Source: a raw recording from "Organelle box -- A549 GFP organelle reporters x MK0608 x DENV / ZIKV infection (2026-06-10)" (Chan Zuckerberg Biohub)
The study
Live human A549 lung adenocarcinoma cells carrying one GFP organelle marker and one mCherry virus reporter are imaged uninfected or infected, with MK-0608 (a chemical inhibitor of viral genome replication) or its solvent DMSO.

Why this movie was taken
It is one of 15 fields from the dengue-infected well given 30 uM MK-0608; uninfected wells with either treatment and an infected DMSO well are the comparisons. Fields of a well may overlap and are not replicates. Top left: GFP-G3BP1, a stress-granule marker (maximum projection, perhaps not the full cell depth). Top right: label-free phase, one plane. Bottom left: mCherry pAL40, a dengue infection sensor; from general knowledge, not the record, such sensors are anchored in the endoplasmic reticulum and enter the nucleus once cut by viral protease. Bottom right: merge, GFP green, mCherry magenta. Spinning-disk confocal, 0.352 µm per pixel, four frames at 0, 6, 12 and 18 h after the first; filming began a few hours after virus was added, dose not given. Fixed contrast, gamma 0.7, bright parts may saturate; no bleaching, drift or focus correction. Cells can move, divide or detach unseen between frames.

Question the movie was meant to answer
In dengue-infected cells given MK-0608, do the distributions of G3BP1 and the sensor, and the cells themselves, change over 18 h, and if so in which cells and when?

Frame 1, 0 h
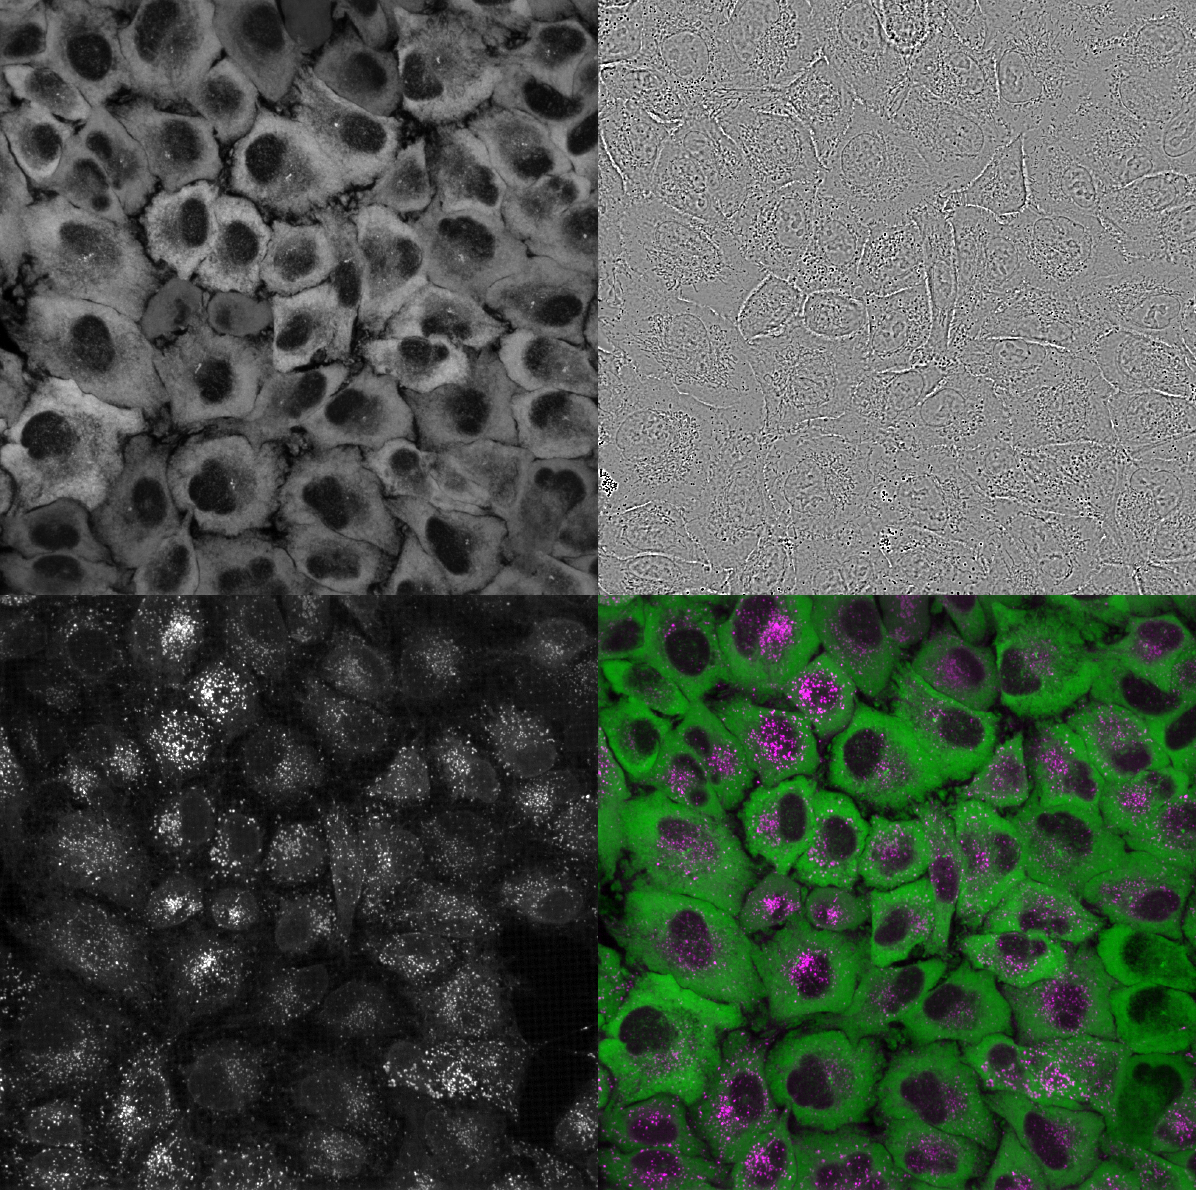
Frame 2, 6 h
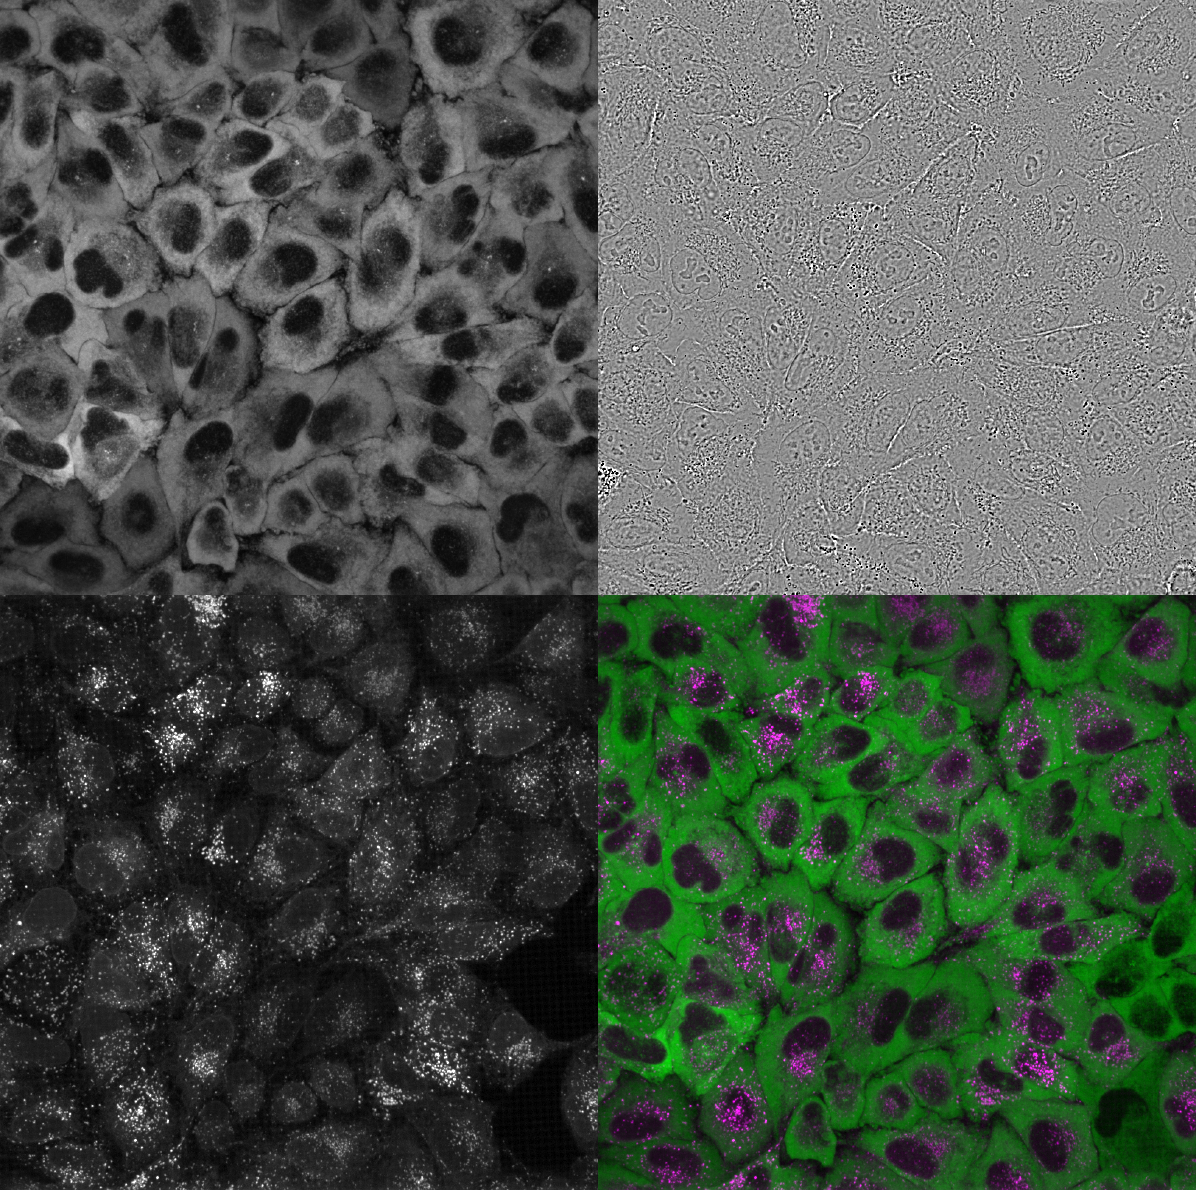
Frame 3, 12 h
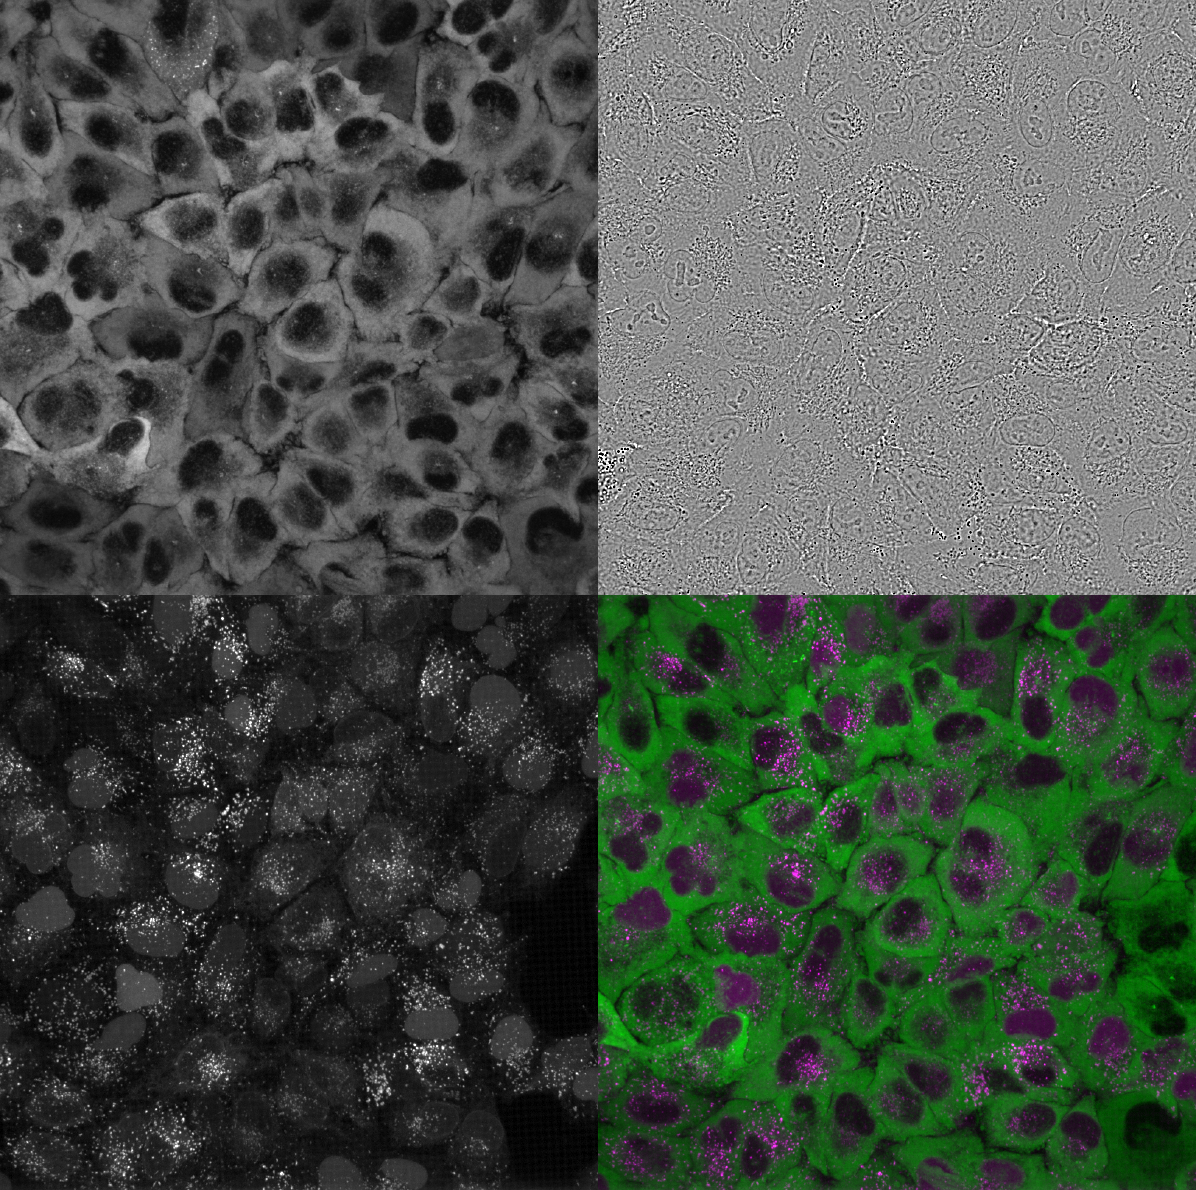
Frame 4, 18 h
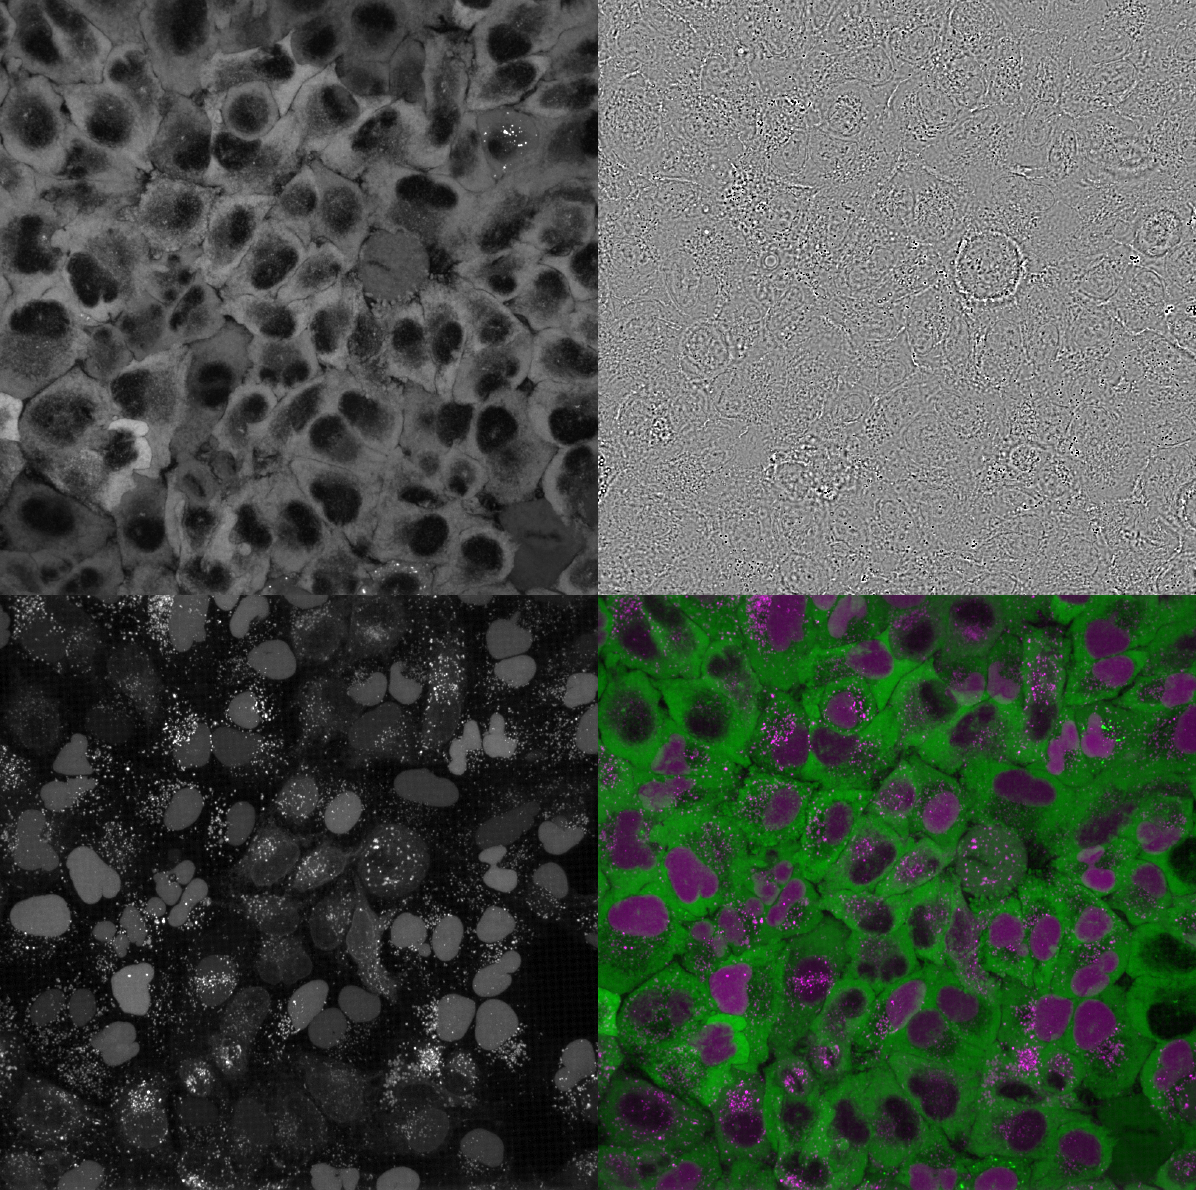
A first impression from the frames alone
G3BP1 condenses in only a few of the many cells with cleaved sensor. Frames: one cell has new G3BP1 puncta at 12 h, and two have them at 18 h, all with filled nuclei. The upper-right cell combines bright puncta with weak diffuse G3BP1, as if the soluble pool had been drawn in, while most neighbours with filled nuclei keep smooth cytoplasmic G3BP1. The 12 h puncta are not found at the same place at 18 h. Inference: condensation may need more double-stranded RNA or PKR activation than sensor cutting does, so the drug could separate protease activity from the stress response. Alternatively granules are brief and most are missed at 6 h spacing.

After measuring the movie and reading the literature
Few dengue-infected cells form stress granules, late
In dengue-exposed cells given a replication blocker, only about 7 of 119 cells whose infection sensor had clearly been cut showed clumps of a stress protein at 18 h, and sensor cutting without clumps is also the early state without the drug, so whether the drug itself separates the two is untested.

What could not be tested comes first: whether the drug itself separates protease activity from granule formation needs each cell aligned to its own time of sensor cutting, in both arms, and that was not done. PKR and double-stranded RNA were not imaged.

The observation holds. In the main field G3BP1 is smooth in nearly all cells at 0 and 6 h apart from perinuclear specks, which uninfected cells share. One cell has scattered puncta at 12 h and two others have granules at 18 h, all with filled nuclei: 3 of 3 confirmed. The 12 h cell seems to persist: a nucleus of similar size and place is brighter at 18 h, while puncta fall from 39 to 4. That is one cell, identified by position, in a projection that may miss depth. In DMSO, 5 of 7 granular positions at 12 h are still granular nearby at 18 h, so brief granules cannot be generalised.

The comparison wells change the interpretation. In infected DMSO cells, clearly filled nuclei are granular in 0/12 at 6 h, 6/31 at 12 h and 13/44 at 18 h; with MK-0608, in 1/25 at 12 h and 7/119 at 18 h over three fields. Uninfected fields show no granular cells at 6-18 h, apart from one unresolved edge object at 0 h. Cut sensor with smooth G3BP1 is thus an ordinary early state, not made by the drug. As drug-treated nuclei fill late, mainly after 12 h, delay is the simplest account.

Evidence against delay alone should be weighed. At sensor level 0.13-0.18, granular cells at 18 h are 0/49 with drug and 5/14 in DMSO; above it, 7/70 and 8/30. A specific drug effect stays possible. However, in DMSO the granular fraction does not rise with sensor level (5/16, 5/14, 5/23, 3/7), so sensor level is a poor measure of infection age, and a dim DMSO nucleus may have been cut long ago. There is one well per arm and one infected DMSO field, nuclei were segmented automatically, and the detector misses faint granular cells such as the 12 h one.

Some fine puncta might be RNase L-dependent bodies, known in A549. The record reports no results. The nearest paper opened shows late, PKR-dependent eIF2alpha phosphorylation in dengue-infected A549; another cites few sporadically oscillating granules in dengue-infected Huh7. What is left as new is the live pairing of sensor and G3BP1 under a replication inhibitor: a new case of a known kind.

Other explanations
1. The drug specifically lowers granule formation at a given amount of sensor cutting. For: 0/49 against 5/14 in the dim band; weaker trends above it. Against: DMSO itself shows 0/12 at 6 h; time since cutting unmatched; one well per arm. About 20%.
2. Granules are brief and missed at 6 h spacing. For: 1 of 1 traced drug cell lost its puncta. Against: in DMSO, 5 of 7 nuclei with >=5 puncta at 12 h have such a nucleus within 40 px at 18 h (coordinates; positions only, not tracked). Not general on this evidence; about 30% as an important contributor, compatible with the best explanation.
3. RNase L-dependent bodies rather than stress granules. For: A549 make them; 12 h puncta are fine and dispersed. Against: some granules are large (up to 4.8 um2 in D3_1). Not decidable without other markers; about 25% for some cells.
4. Artefact. Sensor puncta occur in nearly every cell, uninfected included, without matching GFP granules, against bleed-through. The maximum projection may not span the cell, so granules moving out of depth could mimic loss in the 12 h cell; its box median GFP was steady (0.212, 0.205), which argues against a gross focus change but does not exclude this. About 5% for the granules themselves, higher for their disappearance.

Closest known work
Nearest, PMC10653888 (opened, passages): DENV4 and Zika in A549; eIF2alpha phosphorylation is PKR-dependent, begins after 12 h, peaks at 24 h, late relative to virus production. Same: cell line and lag of the stress response. Differs: no live G3BP1 with a protease sensor and no replication inhibitor in the passages read.
PMC5225315 (opened, passages): no detectable granules in dengue-infected Huh7 cells; cites earlier work (Ruggieri 2012, PMC3873964, not opened) for 'few sporadically oscillating SGs'. Same: rare granules. Differs: cell line, no sensor.
PMC7008361 (opened, passages): small G3BP1-positive RNase L-dependent bodies in A549 after poly(I:C).
PMC8177694 (opened, passages): dengue-infected A549 cells differ individually in RNase L activation; fixed cells, mRNA readout.
PMC9640912 (abstract only): live dengue protease-cleavage reporter.
PMC8857493 (abstract only): flavivirus-driven granule disassembly.
Left as new: a live pairing of protease sensor and G3BP1 in single A549 cells with a replication inhibitor, and the counts.

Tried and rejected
First segmentation gave no output, rewritten. An absolute punctum threshold gave false clusters in bright-GFP cells, so relative contrast was added. Residual detections in nuclei below 0.13: D3_1 at 18 h 1/43, D3_13 at 6 h 1/22, DMSO at 18 h 5/16; at least some of the DMSO ones look like real granular cells with dim nuclei, so they are not dismissed. Loss of soluble G3BP1 was inconclusive. Not run: per-cell tracking aligned to sensor cutting, granule lifetimes, hand-corrected nuclei, second DMSO-infected field, the 12 h cell's own sensor level, check for overlap of D3 fields.

